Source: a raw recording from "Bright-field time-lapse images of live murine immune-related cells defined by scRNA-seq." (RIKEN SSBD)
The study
Single live mouse cells were filmed in bright field, then isolated by an automated cell picker and profiled by single-cell RNA sequencing, which gave each cell its type. One set covers three cell lines (T cell, leukemia, hematopoietic progenitor), imaged as a mixture (inferred from the file name); another covers primary blood T and B cells.

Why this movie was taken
It is one of many recordings in a collection pairing label-free movies with sequencing-defined cell types; it was not chosen for any event. It shows one cell assigned to the T cell line. Greyscale transmitted light, Nikon Ti2-E, 20x objective, one focal plane; brightness is optical contrast and depends on focus, not a reporter. 30 frames, 1 min apart, 0 to 29 min. The field is a 32 x 32 µm crop, apparently re-centred on the cell in each frame (inferred), so travel across the dish cannot be read. Frames were enlarged 4x from 100 x 100 pixels (0.08 µm per pixel as shown), with fixed contrast and no averaging. No treatment is recorded; medium, temperature and substrate are unknown.

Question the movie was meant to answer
What do the shape, outline and internal texture of a live cell of this type look like over about half an hour, and do they change?

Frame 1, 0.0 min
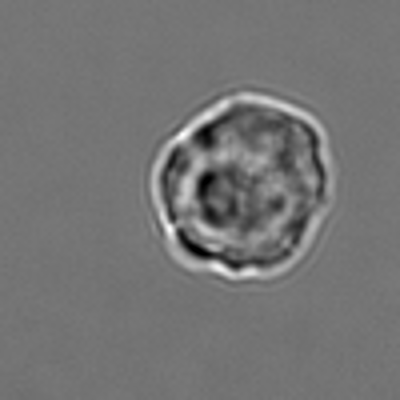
This is a single mouse T-line cell, living and unattached to any neighbour. Its plasma membrane lies over a thin actomyosin cortex, and cytoplasm carrying mitochondria and vesicles surrounds a large nucleus. In lymphocytes generally, myosin II keeps the cortex under tension and tends to round the cell. Local actin assembly or brief detachment of membrane from cortex pushes out ruffles or blebs, and sustained polarity gives a leading edge and a trailing uropod. With no recorded stimulus, the series asks how much of this remodelling a cell does unprompted, and whether its form and texture are stable enough to be matched with its transcriptome.

At the start the cell is rounded but not slack. It spans about 14–15 µm, well above a small resting lymphocyte and in keeping with a growing, blast-like line. Its continuous, sharp border suggests an intact membrane, and its shallow bulges and notches, clearest along the lower margin, suggest uneven cortical tension or low protrusions. No leading edge or uropod stands out, so the cell does not look polarised for migration. The central rounded area with dark patches is probably nucleus with nucleoli or dense chromatin, although vesicles above or below the focal plane could look similar. One frame cannot say whether the bulges are moving.

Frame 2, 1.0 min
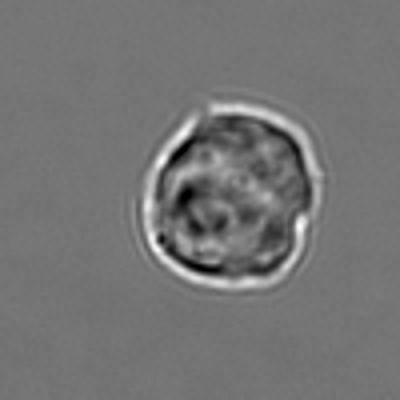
The cell is remodelling its cortex within a minute, so the bulges seen at the start were active surface features rather than a fixed shape. The scalloped lower margin has smoothed into an even curve, as expected if low protrusions were drawn back by cortical tension. On the opposite flank, a slight dent has sharpened into a step, with the membrane above it standing outside the membrane below. This could be the edge of a broad ruffle or bleb, or a local contraction furrow; one interval cannot separate them.

The border also fades at one upper point. The cell keeps its diameter and shows no spilled contents, so this is more likely membrane tilting or leaving the focal plane than a rupture.

Inside, the dark patches of the presumed nuclear region are rearranged and lie about 1 µm closer to the near edge. The nucleus may have shifted, but slight rolling of a loosely held cell could also contribute. There is still no clear front or uropod.

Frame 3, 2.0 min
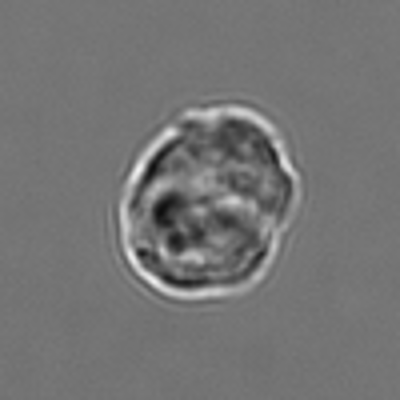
The cell is pushing out surface on one side while the rest of its cortex stays smooth. The flank step has become a shallow bulge about 6 µm long, with an indentation at each end, which favours a protrusion over a lone contraction furrow. Its broad base and minute-scale growth fit either a low bleb, filled by cytoplasmic pressure, or an actin-driven ruffle; without an actin marker they look alike.

At the upper gap, a membrane segment now sits slightly outside the neighbouring border. The gap was probably the overlapping edge of a second low protrusion, which further weakens the rupture reading.

The darkest internal patches largely keep their spacing from the near edge, so the earlier inward shift has not continued. Finer, probably organelle-rich cytoplasm lies toward the protruding side and the presumed nucleus opposite. That asymmetry could be early polarity, but no sustained front or uropod has formed.

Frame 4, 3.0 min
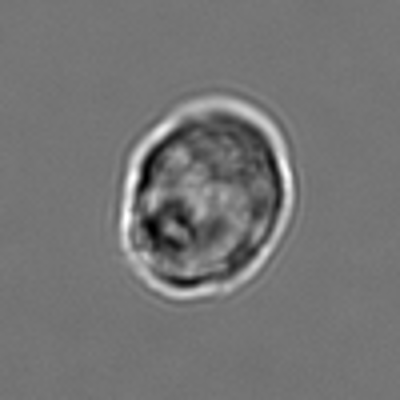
The cell has drawn its protrusions back in, and its cortex is again an almost even, taut curve. The flank bulge and its two indentations are gone, and the overlapping upper border is now one continuous line, so no rupture occurred. Loss within a minute suits a bleb, which in other cells regrows an actomyosin cortex and is pulled back, but a folding ruffle could vanish as fast. Activity may be shifting rather than stopping: a small shoulder with a notch now marks the opposite lower flank. The early asymmetry has not become a lasting front, although the cell is slightly more elongated.

The dark patches have regrouped into a ring about 3 µm across, roughly 1 µm closer to that flank. Such rapid rearrangement weakens my reading of them as nucleoli or chromatin; clustered vesicles or other organelles beside the nucleus now seem likelier, though rolling or a focus change could contribute. The smoother rounded area next to them may be the nucleus.

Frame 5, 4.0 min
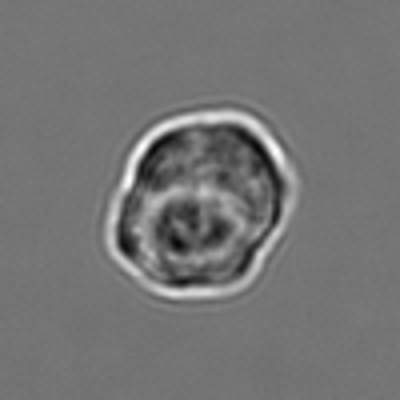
The cell is protruding again, this time most strongly at the lower flank where a small shoulder had appeared. That membrane now stands about 1 µm outside the border above it, along some 7 µm, with a sharp step at its upper end. The opposite flank carries a fainter, shallow bulge with a concavity below it. Outgrowth on both sides, with the long axis shortening, makes the cell rounder and broader. Cortical tension is probably yielding in several places while cytoplasm is redistributed, although actin-driven ruffling is equally possible. Simultaneous activity on both sides argues against a single leading edge.

Inside, the dark patches have spread from a ring into separate clumps within a pale-rimmed oval about 8 by 6 µm. This looks more like a nucleus containing nucleoli or dense chromatin, so my previous shift toward vesicles was premature. Nuclear rotation, cell rolling or a focal change could explain the rearrangement; one plane cannot separate them.

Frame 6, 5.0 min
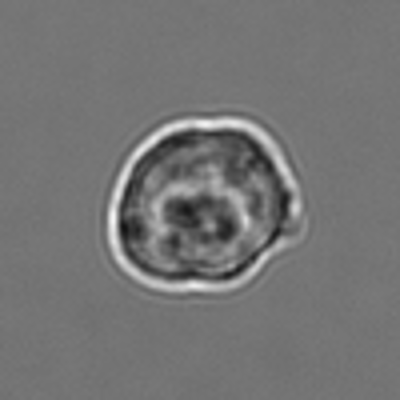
The cell has switched its main outgrowth to the opposite flank. The broad lower-flank bulge and its sharp step have been absorbed into a smooth curve, while the faint bulge across the cell has become a compact protrusion standing about 1.5 µm beyond the neighbouring border. Its interior is pale and lacks coarse organelles, and a dark line continues beneath it along the old cell edge. That favours a bleb, in which membrane lifts off the cortex and clear cytosol fills the space, although a thin ruffle seen on edge could look similar. Retraction on one side may have helped pressurise the other, but one interval cannot show this.

The pale-rimmed oval persists with dark clumps inside, supporting a nucleus with nucleoli or dense chromatin. The clumps have again changed spacing, so rotation or a focal shift remains possible. The protrusion lies on the flank that bulged at 2 min, near the lower end of that bulge, so activity has returned there; its switching between flanks still argues against a stable leading edge so far.

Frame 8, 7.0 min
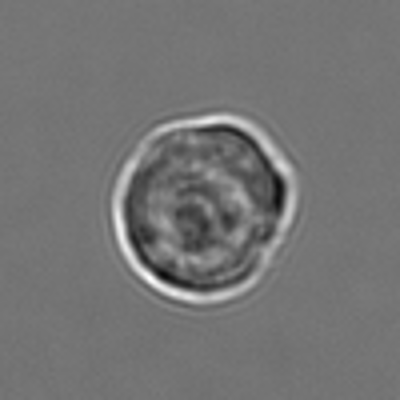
The cell completes another cycle of outgrowth and recovery, and the small flank protrusion turns out to be the start of a larger one. By 6 min it had widened into a shallow bulge about 8 µm long, pinched at its upper end by a sharp notch. Granular cytoplasm replaced the clear interior and the dark line beneath it was gone. This fits a bleb spreading sideways as the old cortex dismantles, though a broadening ruffle could look similar, and the border lost about a fifth of its contrast in the same minute, so refocusing may add to the change in texture. A faint fringe outside the opposite border at 6 min was probably a brief low membrane lift or tilted membrane. By 7 min the bulge is mostly drawn in and its notch softened, probably by renewed cortical contraction, while the lower margin beside it fills outward by nearly 1 µm, as if cytoplasm were pushed there.

The same flank bulged at 2 min, so it may be a recurrently weak stretch of cortex, unless the cell has rolled.

The pale-rimmed oval still holds dark clumps, supporting a nucleus, but their lower contrast also suggests a focal shift.

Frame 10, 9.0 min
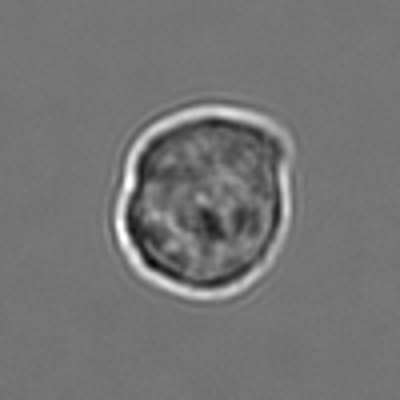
The cell clears one protrusion and raises another, with the active cortex shifting toward its upper end. By 8 min the notch and dent left by the flank bulge have filled out, and the outline is gently angular, with shallow concavities at several places, probably from uneven cortical tension. By 9 min the upper surface forms a broad cap, ending in a shoulder about 0.7 µm proud of the flank below and, across the cell, in a sharper indentation. A faint inner contour beneath the shoulder fits membrane lifting off cortex as a bleb, but a folded ruffle remains possible. Because this shoulder lies above the earlier bulge, activity may be spreading along the cortex rather than recurring at one weak spot.

Two central dark clumps stay about 2–3 µm apart while shifting roughly 1.5 µm toward that flank, as nucleoli carried with a nucleus might, although rolling could do the same. The pale nuclear rim is now hard to trace. The cap spans both sides, but one frame of it does not establish a leading edge.

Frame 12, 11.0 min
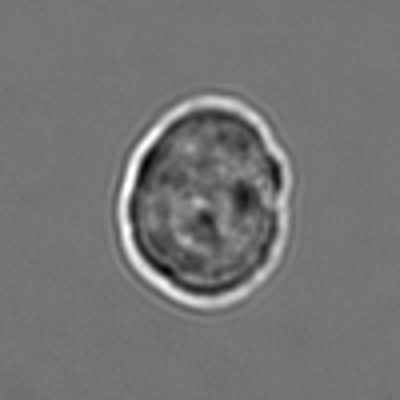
The cell turns its long axis and lengthens slightly while the protrusion on its active flank spreads and is then partly drawn back. By 10 min the small shoulder has swollen into a broad, rounded lobe, its lower edge advancing about 3 µm down the flank. By 11 min the upper part has retracted, leaving a compact bulge about 4 µm long above a notch that has stayed nearly in place. Sideways spread followed by recovery from one end suits a bleb whose cortex is rebuilt progressively, although a travelling ruffle could look similar. Activity that had reached the upper end is thus back at mid-flank.

The opposite indentation has smoothed away. The long axis gains only about 0.7 µm, to about 17 µm, with the width nearly unchanged; much of the apparent stretch comes from the axis swinging from oblique toward the upper and lower poles. Cortical reshaping, or rolling of a non-spherical cell, could explain this; there is no clear front or uropod.

The central dark clump stays within about 0.5 µm of its place while its neighbour shifts nearly 2 µm upward beside the notch. The line joining them turns by about 20°, in the same sense as the cell's axis. That fits rotation of the nucleus or the whole cell, but the neighbour may instead be a separate organelle cluster.

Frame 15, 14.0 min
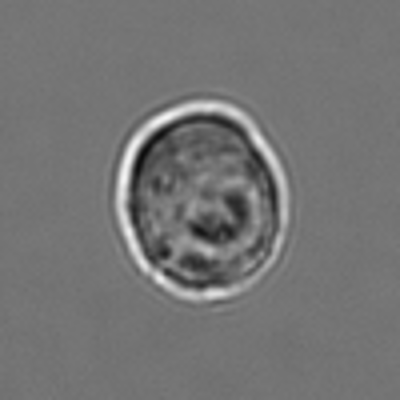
The cell pulls in its flank protrusion, spreads the remodelling around its outline, then tightens and shortens. By 12 min the compact bulge has shrunk to a slight corner, but its notch is still about 0.3 µm deep and closes only by 13 min, consistent with a bleb regaining a contractile cortex. The cell is most elongated at 12–13 min, at about 17.5 by 13.5 µm. At 13 min the outline turns angular, with a new shoulder on the opposite upper side and straightened flanks, so tension is probably uneven. By 14 min these corners have softened, the long axis has fallen to about 16 µm while the cell widens slightly, and its projected area has dropped by about 5%. The earlier elongation was therefore transient, not the start of a front-rear axis; cortical contraction or a slight roll could explain its reversal. Small breaks in the lower border at 14 min may mark a new low protrusion or tilted membrane.

The two dark clumps keep roughly the same positions, then appear joined as a curved band within a pale-bordered region. They hardly turn while the outline's long axis swings by about 20°, so the cortex seems to be reshaping around a steadier interior. Their persistence as a pair favours nucleoli or dense chromatin in one nucleus, weakening my separate-organelle reading. A slight focus change or rotation could make them appear joined without true fusion.

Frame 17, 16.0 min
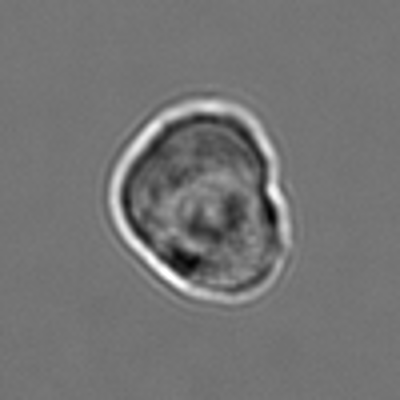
The cell breaks its brief rounding and becomes lopsided, with cortex flattening on one side while membrane pushes out across from it. By 15 min the lower flank has straightened and the active flank has a blunt corner. By 16 min that flank is notched between a broad upper cap and a lower lobe. The pinch fits locally stronger actomyosin contraction, with cytoplasm displaced into weaker cortex beside it. The lobe's granular filling and faint, discontinuous outer border suit a spreading bleb or tilted ruffle. The lower-border breaks at 14 min did not grow into a protrusion; that stretch flattened instead.

Beside the flattened flank, a dark streak about 4 µm long has condensed into a compact patch, probably organelles gathered there, or a membrane fold refracting light. The two nuclear clumps separate at 15 min, then look joined again, which supports the focus or rotation explanation over fusion. This is the strongest asymmetry in several minutes, but it is too brief to call polarity.

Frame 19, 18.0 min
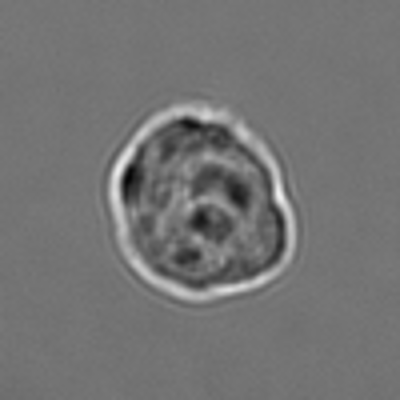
The cell deepens its flank pinch for another minute, then releases it abruptly and spreads remodelling over more of its cortex. By 17 min the sharp notch has become a smooth concavity that is broader and slightly deeper, about 0.6 µm, leaving the lower lobe with a continuous border. By 18 min it has largely filled, as expected if local contraction eased, but the lobe persists as a low bulge. Across the cell, the flattened flank bows outward after a pale strip appears beneath its membrane at 17 min, as expected of a low bleb, though tilted membrane could look similar. At 18 min the upper border turns rough and uneven, probably small blebs or ruffles.

The dark patch beside the flattened flank barely moves as the border pulls away, so it was more likely an organelle cluster than a membrane fold. New dark patches beneath the upper and side membrane could be either.

The presumed nucleolar or chromatin clumps form a ring, then two bodies split by a pale arc. The interior changes more between 17 and 18 min than in any earlier minute, and turning within the image plane explains little of it, so a roll out of plane or a focus change is likelier. The lopsidedness has eased, arguing against lasting polarity.

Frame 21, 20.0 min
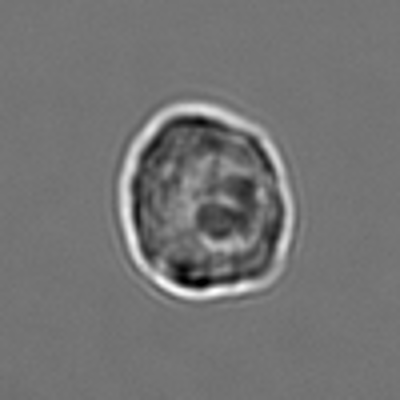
The cell moves its cortical activity to the upper shoulder, then tightens, narrowing from about 15 to 14 µm with its length little changed. By 19 min the rough upper border has become a broad, pale, indistinct strip, and the flank lobe has narrowed to a blunt corner. By 20 min the strip has resolved into a defined shoulder with a pale streak beneath it, fitting a low bleb regaining its cortex, although tilted membrane remains possible. The lobe is absorbed into a smoother flank, and a small corner appears below it. This reads as redistributed cortical tension, not a lasting front.

The dark patch that appeared under the opposite side membrane at 18 min thins to a line and disappears, so it was more probably a membrane fold or an edge effect than an organelle cluster. The older lower clump instead seems to move about 1.5 µm to the lower margin, which suits carried organelles.

The central pair keeps roughly its place, arguing against whole-cell rotation within the image plane. Its lower member is now a smooth, pale-edged body about 3 µm across: a large nucleolus is plausible, but so is a vacuole.

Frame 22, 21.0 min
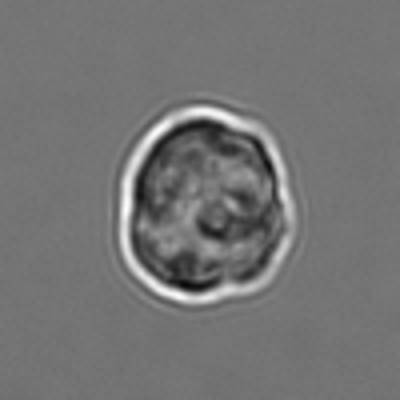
The cell redistributes cortical tension without changing overall size: several low bulges now meet at notches, while it stays about 14 µm wide and 16 µm long. On the active flank, a small corner about 3 µm long has formed beneath a fresh indentation. Its faint border and pale interior fit a new bleb, though a tilted ruffle is possible. The flank below it has straightened. The lower margin has dented, and the surface beyond the dent has filled outward into a rounder curve, consistent with local contraction beside yielding cortex. The upper shoulder persists behind a clearer notch, so it has not yet been withdrawn. Activity at several sites again argues against one leading edge.

The central pair holds its place and its dividing pale arc, but the lower body now has a pale centre and a dark crescent. That makes the uniform, smooth body I described at 20 min less secure; a focus shift could explain the change, and nucleolus versus vacuole remains open.

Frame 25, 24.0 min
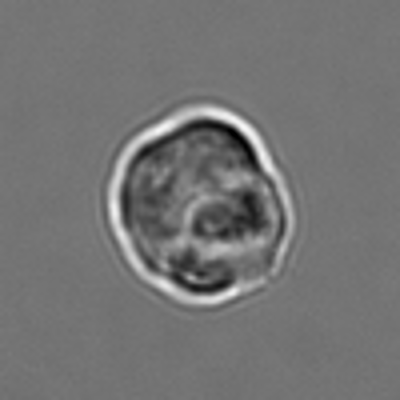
The cell keeps shifting which stretches of cortex tighten and which yield, and grows about 1 µm wider with little change in length. By 22 min the upper shoulder is absorbed and the opposite flank shallowly dents. By 23 min the lower half spreads to both sides, with notches flanking the lower margin. By 24 min the upper surface opposite the active flank has sunk inward, while the membrane bows out below it. On the active flank, a low bulge meets a dent at its upper end. Below it, a patch 3–4 µm across is smooth, nearly organelle-free and thinly bordered, fitting a bleb filling with clear cytosol. A small gap in its border is more likely tilted membrane than rupture, since nothing spills.

The central pair merges into a dark, granular group about 6 µm long beneath a pale arc, nearer the active flank. My nuclear reading is less secure: this may be an organelle cluster beside a nucleus in the smoother upper half, or nucleoli viewed at another focus or angle.

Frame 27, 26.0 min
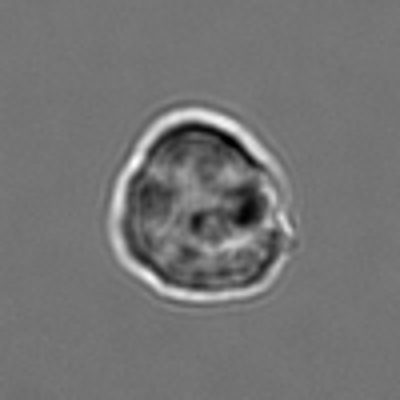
The cell draws its active flank into a point and then partly rounds it off. By 25 min its lower half tapers to a corner near the earlier border gap, and a thin process extends about 1–2 µm beyond it. This could be a filopodium, a ruffle seen edge-on or, if the cell is touching the substrate, a retraction fibre. The formerly clear patch shows granular cytoplasm, consistent with organelles entering a bleb as its cortex rebuilds, although the border fades in the same minute, so a focal shift may have brought deeper cytoplasm into view.

By 26 min that region is a rounded lobe, while the mid-flank above is indented, with a short bright fold and remnant of the process at the junction. Local contraction probably pinched and folded the membrane there. The taper briefly resembled a uropod, but its loss within a minute argues against stable polarity. The opposite upper surface is also notched.

The dark group separates into a compact clump beside the pinch and a smaller one about 4 µm away. Organelles gathering there, or nucleoli refocused or rotated, could explain this; the nuclear boundary remains uncertain.

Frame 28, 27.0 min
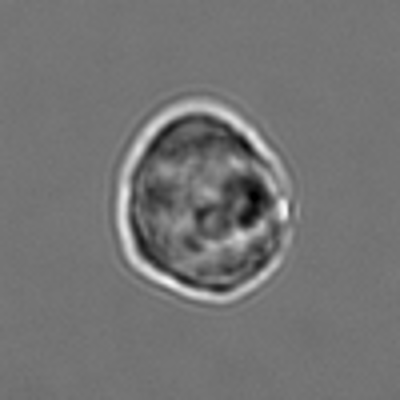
The cell is releasing the pinch in its active flank and smoothing its cortex, lengthening by about 0.4 µm and narrowing by a similar amount at unchanged area, so it is changing shape rather than size. The mid-flank indentation is shallower, and the notch on the opposite upper surface is now an even curve, as expected if local contraction eased. The lobe below the pinch has flattened and the lower margin has become a blunt corner, so tension probably remains uneven. The thin process has almost gone, leaving a compact bright spot less than 2 µm long at the flank's apex. This fits membrane drawn in and folded there, though a small protrusion seen end-on could look similar. Its quick loss argues against a lasting uropod or stable attachment.

The dark clump stays beside this site but has become a curved group with two dense spots. It remains about 4 µm from its smaller neighbour, now resembling a partial ring around a paler centre. Its persistence as the pinch relaxes suggests it was not merely a shadow of the fold, but organelles and nucleoli remain possible.

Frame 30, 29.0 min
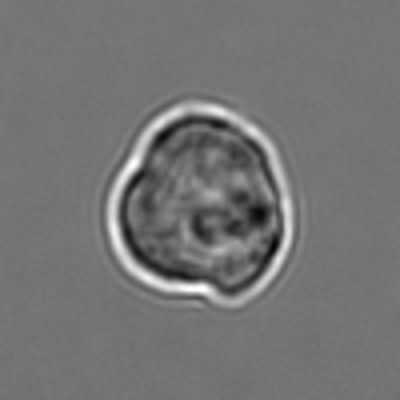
The cell resolves its flank fold and transfers indentation to two other places, ending broadly three-lobed. By 28 min the bright spot at the active flank has been absorbed into a nearly continuous border, supporting folded membrane over a stable attachment, while the lower margin begins to hollow. By 29 min that hollow is a sharp notch about 0.5 µm deep beside a small rounded lobe, and a second notch cuts the opposite upper flank as the surface below it bows out. The cell is about 1 µm wider at nearly unchanged length, and its projected area has risen by about 7% in two minutes to the largest of the recording. Local contraction probably displaced cytoplasm into neighbouring, yielding cortex, but the cell may also have flattened slightly or rolled; blebs and ruffles remain indistinguishable.

The dark group compacts, then separates into several spots, the densest still beside the active flank and about 4 µm from a central crescent. Organelles or nucleoli remain possible.

Over 29 min no rupture is seen, but outline and internal texture change by the minute and no lasting front or uropod forms. The cell's size is therefore steadier than any single frame's shape or texture.

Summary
This T-line cell shows no rupture while continually reshaping its surface. In lymphocytes generally, actomyosin tension rounds the cell, while pressure-driven blebs or actin-driven ruffles push membrane outward; here contrast is optical, so I infer those forces. Low bulges appeared and were withdrawn within one to a few minutes: a flank bulge at 2 min was gone by 3 min, both sides bulged at 4 min, and a small protrusion at 5 min spread at 6 min and receded by 7 min. In other cells blebs expand in about 10–30 s and retract over 1–2 min (PMC4632591), so one frame a minute can catch them but not follow their growth. The cell lengthened from about 15.5 µm at 7–8 min to 17.5 µm at 12 min, then shortened and smoothed by 14 min. Its long axis turned by about 55° between 7 and 18 min, and from 11 min the central pair of dark bodies did not turn steadily with it, which suggests cortical reshaping more than spinning of the whole cell. A flank pinch formed at 16 min, deepened at 17 min and mostly relaxed at 18 min. Several low bulges coexisted at 21 min, a pointed flank with a thin process formed at 25 min and was lost by 27 min, and deep notches made the cell lobed at 29 min. Dark internal bodies regrouped throughout, with their identity unresolved. No lasting front or uropod formed.

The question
The movie answers this partly. For this one cell, the outline is rounded to irregular, about 13.5–17.5 µm across, with a continuous border apart from brief gaps that may reflect focus or tilt. Its shape changes by the minute without settling: compare the scalloped outline at 0 min, broad bulges at 4 min, smooth oval at 14 min and notched form at 29 min. Projected area varies by only about 3% around its mean and ends about 5% above its starting level, which could be spreading, growth or a changed viewing angle. Internal texture also changes, from a pale-rimmed oval with dark clumps (4 min) to scattered spots near one flank (29 min), but rotation and focus could produce much of that. One cell cannot show what is typical. Three other cells of this line ranged from rounder and quieter to more active than this one. A leukemia cell stayed nearly round, but a smaller progenitor cell also reshaped strongly, so surface activity alone may not separate the types.

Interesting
1. The flank that bulged at 2 min did so again at 5–6, 10–11, 16 and 21 min. However, averaged over the recording its border moved only about 12% more than the rest of the outline, so activity is nearly uniform around the cell. A locally weak cortex or weak latent polarity is possible; confidence is low. Imaging membrane, F-actin and myosin II in 3D, with a nuclear landmark, would test it.

2. The protrusion at 5 min had a clear interior and a dark line along the old edge; by 6 min it was granular and the line was gone. A patch clear at 24 min was also granular at 25 min. This suggests bleb filling followed by organelle entry, but the border lost about a fifth of its contrast in both of those minutes, so refocusing could contribute. Confidence is low to moderate. Imaging membrane, actin and mitochondria every few seconds, with myosin or Arp2/3 inhibition, would separate blebs from ruffles; in primary T cells, reducing Arp3 disrupts lamellipodia and favours blebs (PMC7028084).

3. A dark group lay near the active flank from 24 to 29 min, beside the 26-min pinch. It may be organelles gathering at a contractile site, or nucleoli in a rotating nucleus. Confidence is low. DNA, nucleolar and mitochondrial dyes with z-stacks would decide.

